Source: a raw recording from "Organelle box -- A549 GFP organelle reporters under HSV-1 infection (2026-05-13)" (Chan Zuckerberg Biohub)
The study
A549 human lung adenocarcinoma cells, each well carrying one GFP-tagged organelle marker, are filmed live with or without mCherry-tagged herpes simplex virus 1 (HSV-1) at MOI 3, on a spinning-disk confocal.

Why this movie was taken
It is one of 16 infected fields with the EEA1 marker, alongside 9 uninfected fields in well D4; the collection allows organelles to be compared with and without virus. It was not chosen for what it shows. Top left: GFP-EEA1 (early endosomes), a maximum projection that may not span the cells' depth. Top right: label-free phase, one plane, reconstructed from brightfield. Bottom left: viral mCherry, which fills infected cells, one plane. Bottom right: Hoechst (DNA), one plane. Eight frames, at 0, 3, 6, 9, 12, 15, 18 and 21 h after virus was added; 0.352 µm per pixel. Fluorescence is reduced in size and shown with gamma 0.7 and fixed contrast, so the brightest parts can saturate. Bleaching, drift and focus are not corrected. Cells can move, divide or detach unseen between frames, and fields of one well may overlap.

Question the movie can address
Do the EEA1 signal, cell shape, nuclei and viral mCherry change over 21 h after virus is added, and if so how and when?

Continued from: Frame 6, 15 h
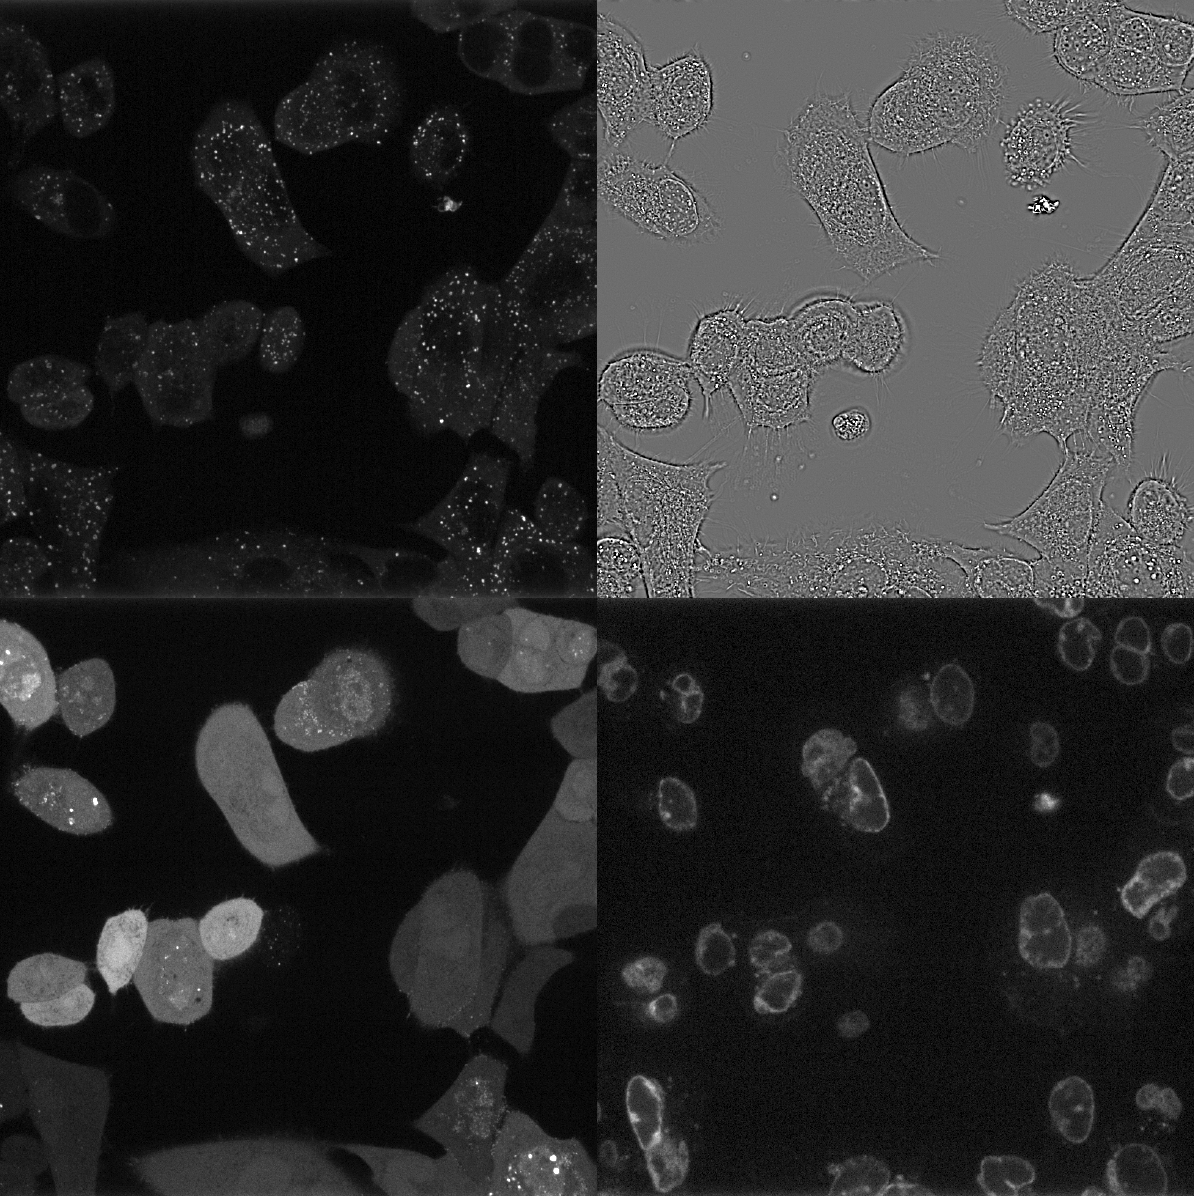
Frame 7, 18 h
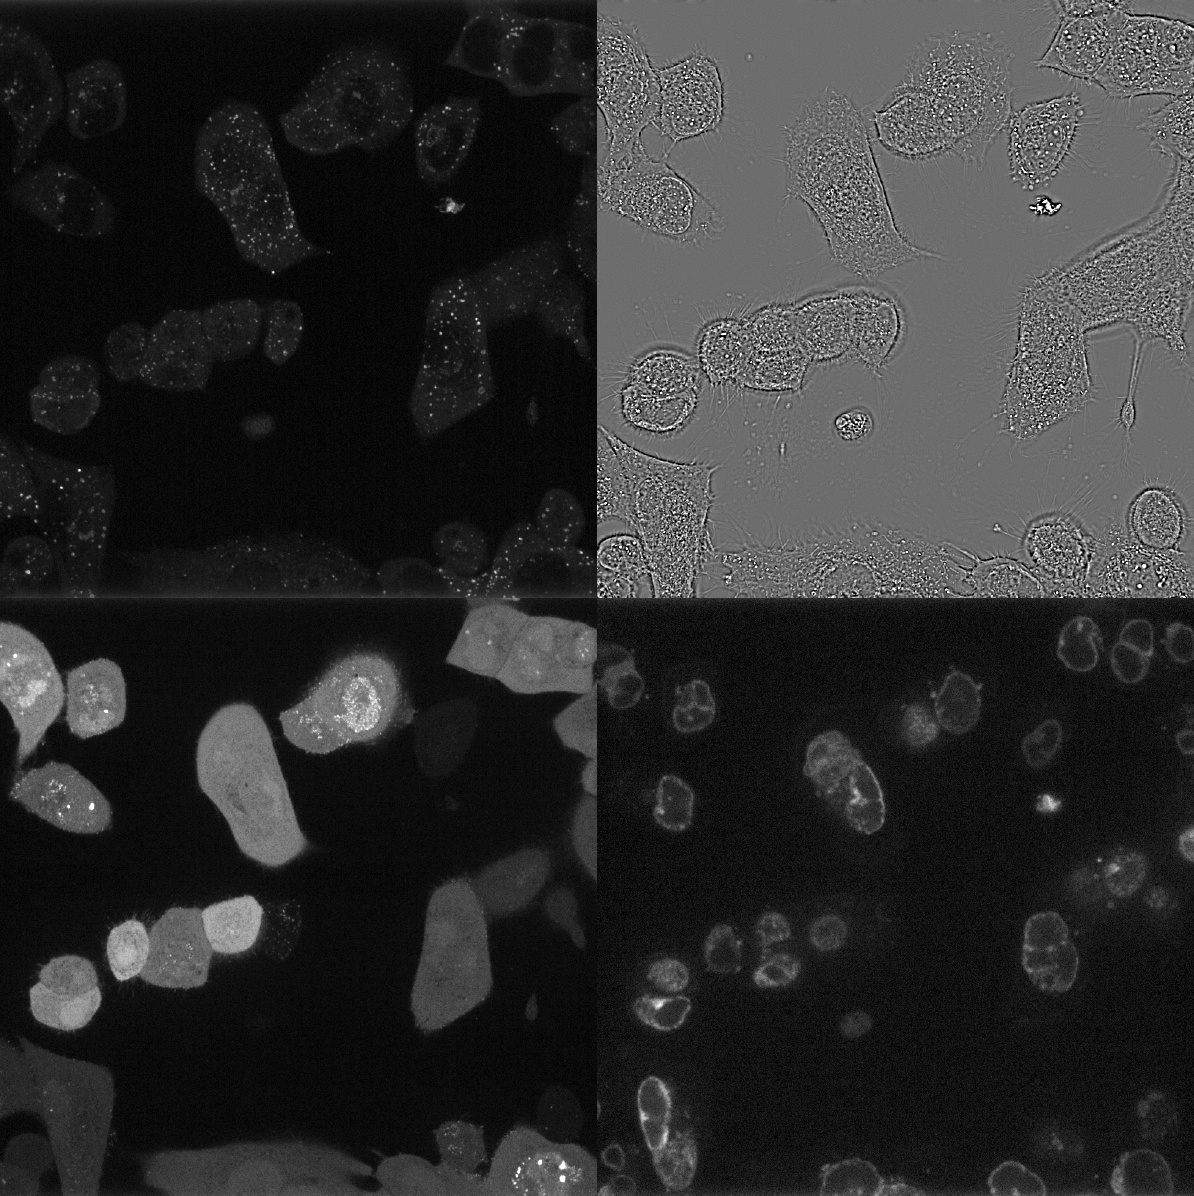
The right sheet is now coming apart, probably because its cells are losing attachment to the ground and to each other. Its left cell has narrowed and the neighbour that surrounded it appears to have withdrawn to a patch touching its upper end, while the spindle-shaped cell beside them has drawn up its long process. A thin tether with a small body at its end is left behind, though which of these cells it came from is unclear. The sharp boundary that remains fits overlapping rather than fused cells. A spread, mCherry-positive cell below has also become compact, while the rounded cell at the upper right has elongated and gained faint mCherry, so its rounding was partly reversible and it is a late expresser.

In the upper pair, granular mCherry has grown into a dense patch over one nucleus, perhaps virus particles or product in or around it, and EEA1 puncta have faded there. The elongated cell and the narrowed right cell still hold many puncta despite rising mCherry, although the elongated cell's are dimmer again, so endosome loss does not follow mCherry level alone. In the elongated cell and some cells at the left, part of the remaining EEA1 now gathers beside the nucleus, as described for early endosomes drawn towards HSV-1 assembly compartments [PMC7948757].

The right cell's nucleus shows dark chambers separated by chromatin strands. The neighbour beside the left cluster keeps mCherry specks without a clear diffuse signal, leaving their origin open.

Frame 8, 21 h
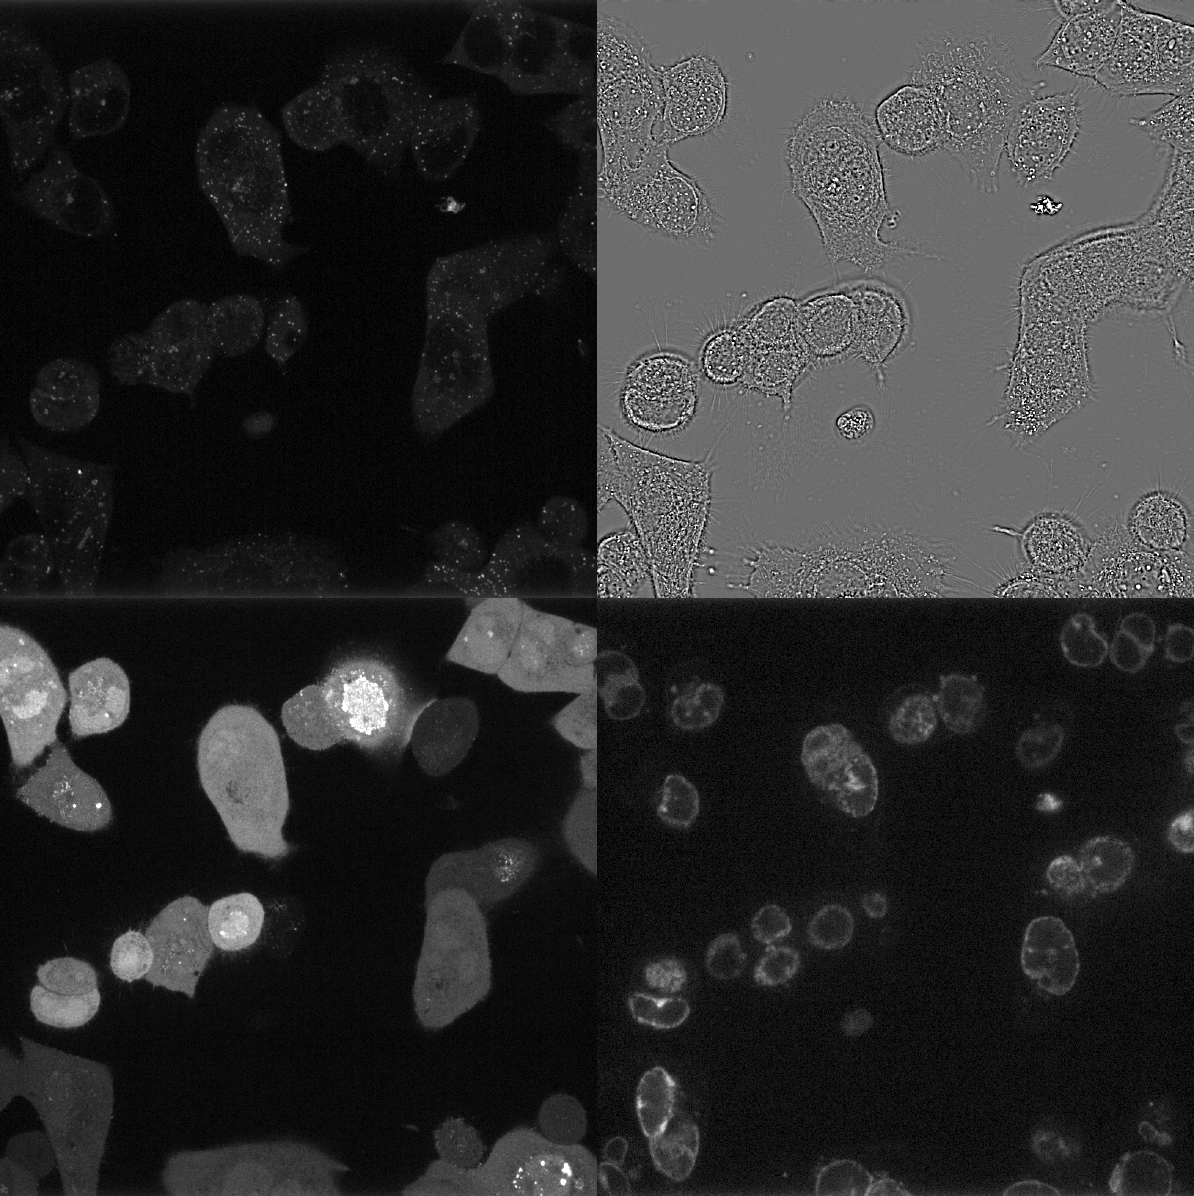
Infected cells are further concentrating viral product at their nuclei. In the upper pair, the granular mCherry patch has become a dense, partly saturated mass over a nucleus whose EEA1-free area it fills, while the companion cell has rounded. The rightmost bright cell of the left cluster has also rounded, with mCherry now about twice as bright within its Hoechst rim as in its cytoplasm, and a new granular patch marks the right sheet's dimmer cell. Capsid assembly in nuclei could explain this. Aggregates are as plausible without knowing the tagged protein, since some fluorescent capsid tags form nuclear aggregates that often lack capsids [PMC3432071], and overlying product is not excluded.

EEA1 puncta have now dimmed and thinned in the elongated cell and the narrowed right cell, which had kept them longest. Across the field only about 31 puncta remain per 1,000 square micrometres of cell, against about 80 at 0 h, while uninfected fields still hold about 80. Bleaching therefore cannot account for most of the loss, though depth in rounded cells could contribute. Small puncta persist, some gathered beside nuclei, so early endosomes are not abolished.

The right sheet's dimmer cell has spread back along its neighbour, so the 18 h separation was not steady breakup. Late expressers at the upper and lower right have gained mCherry, while the speck-bearing cell still lacks clear diffuse signal.

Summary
Early endosomes carry EEA1, which binds PI3P and helps tether membranes for fusion. HSV-1, as known from other work, delivers its genome to the nucleus and redirects host synthesis. At 0 h the cells were mostly spread and joined, with abundant EEA1 puncta and no mCherry. They drew apart by 3 h and left wide gaps by 6 h, when viral product first became detectable. mCherry rose sharply at 9 h and filled most cells by 12 h, with late expressers catching up through 21 h. Hollow nuclei were suggested at 6 h and widespread by 12 h, probably because replication compartments displaced host chromatin. Left-cluster cells contracted by 15 h, yet equally or more mCherry-bright cells stayed spread, and others flattened or respread. EEA1 puncta thinned by 6 h, before they dimmed; dimming began at about 9 h, unevenly, and by 21 h puncta were faint and sparse in most cells. mCherry clusters lay over some nuclei from 9 h and had become dense at several by 21 h, perhaps through capsid assembly or aggregation.

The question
All four changed. mCherry onset at 6 h and its rise from 9 to 21 h are firm, as is the remodelling of nuclei seen at 12 and 15 h. Cell cover fell from about 85% to 41% of the field, while three uninfected fields filmed identically became more covered, to 91-93%; their nuclei stayed filled and some cells divided. EEA1 puncta fell from about 80 to 31 per 1,000 square micrometres of cell, and similarly in a second infected field, but stayed near 80 in all three uninfected fields. Bleaching therefore cannot explain most of the loss; depth in rounded cells may add to it. Hoechst dims in both wells and says little. Retraction and EEA1 thinning begin before or with detectable mCherry and do not follow its level cell by cell. Virus is the likely cause, but one infected and one uninfected well cannot exclude a well effect or show the mechanism.

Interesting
First, the narrow cell with the knobbly nucleus and its neighbour look separate at 6 h, but by 9 h one elongated, evenly mCherry-filled body holds two nuclei without an internal boundary. This could be fusion, engulfment or close overlap; the even mCherry, where other overlapping cells show brightness steps, favours shared cytoplasm, with moderate confidence. Membrane labels in two differently tagged populations, imaged in depth every few minutes, would separate these.

Second, a late expresser in the upper pair, dim at 12 h, gathers granular mCherry over its nucleus from 15 h and carries a partly saturated mass there by 21 h. Its accumulation is clear, but its nature and depth are not. Z-stacks with lamin and capsid staining, then electron microscopy, could distinguish capsids, aggregates and overlying product.

Third, the elongated cell keeps its number of EEA1 puncta through 15 h despite substantial mCherry, but they have already dimmed by about 30% since 12 h; their number falls by 21 h, while some EEA1 gathers beside the nuclei. EEA1 may leave endosomes, or endosomes may merge into viral assembly membranes, as proposed in another cell type [PMC7948757]. Tracking single cells with a PI3P probe and total EEA1 measurements, against uninfected controls, could test this.

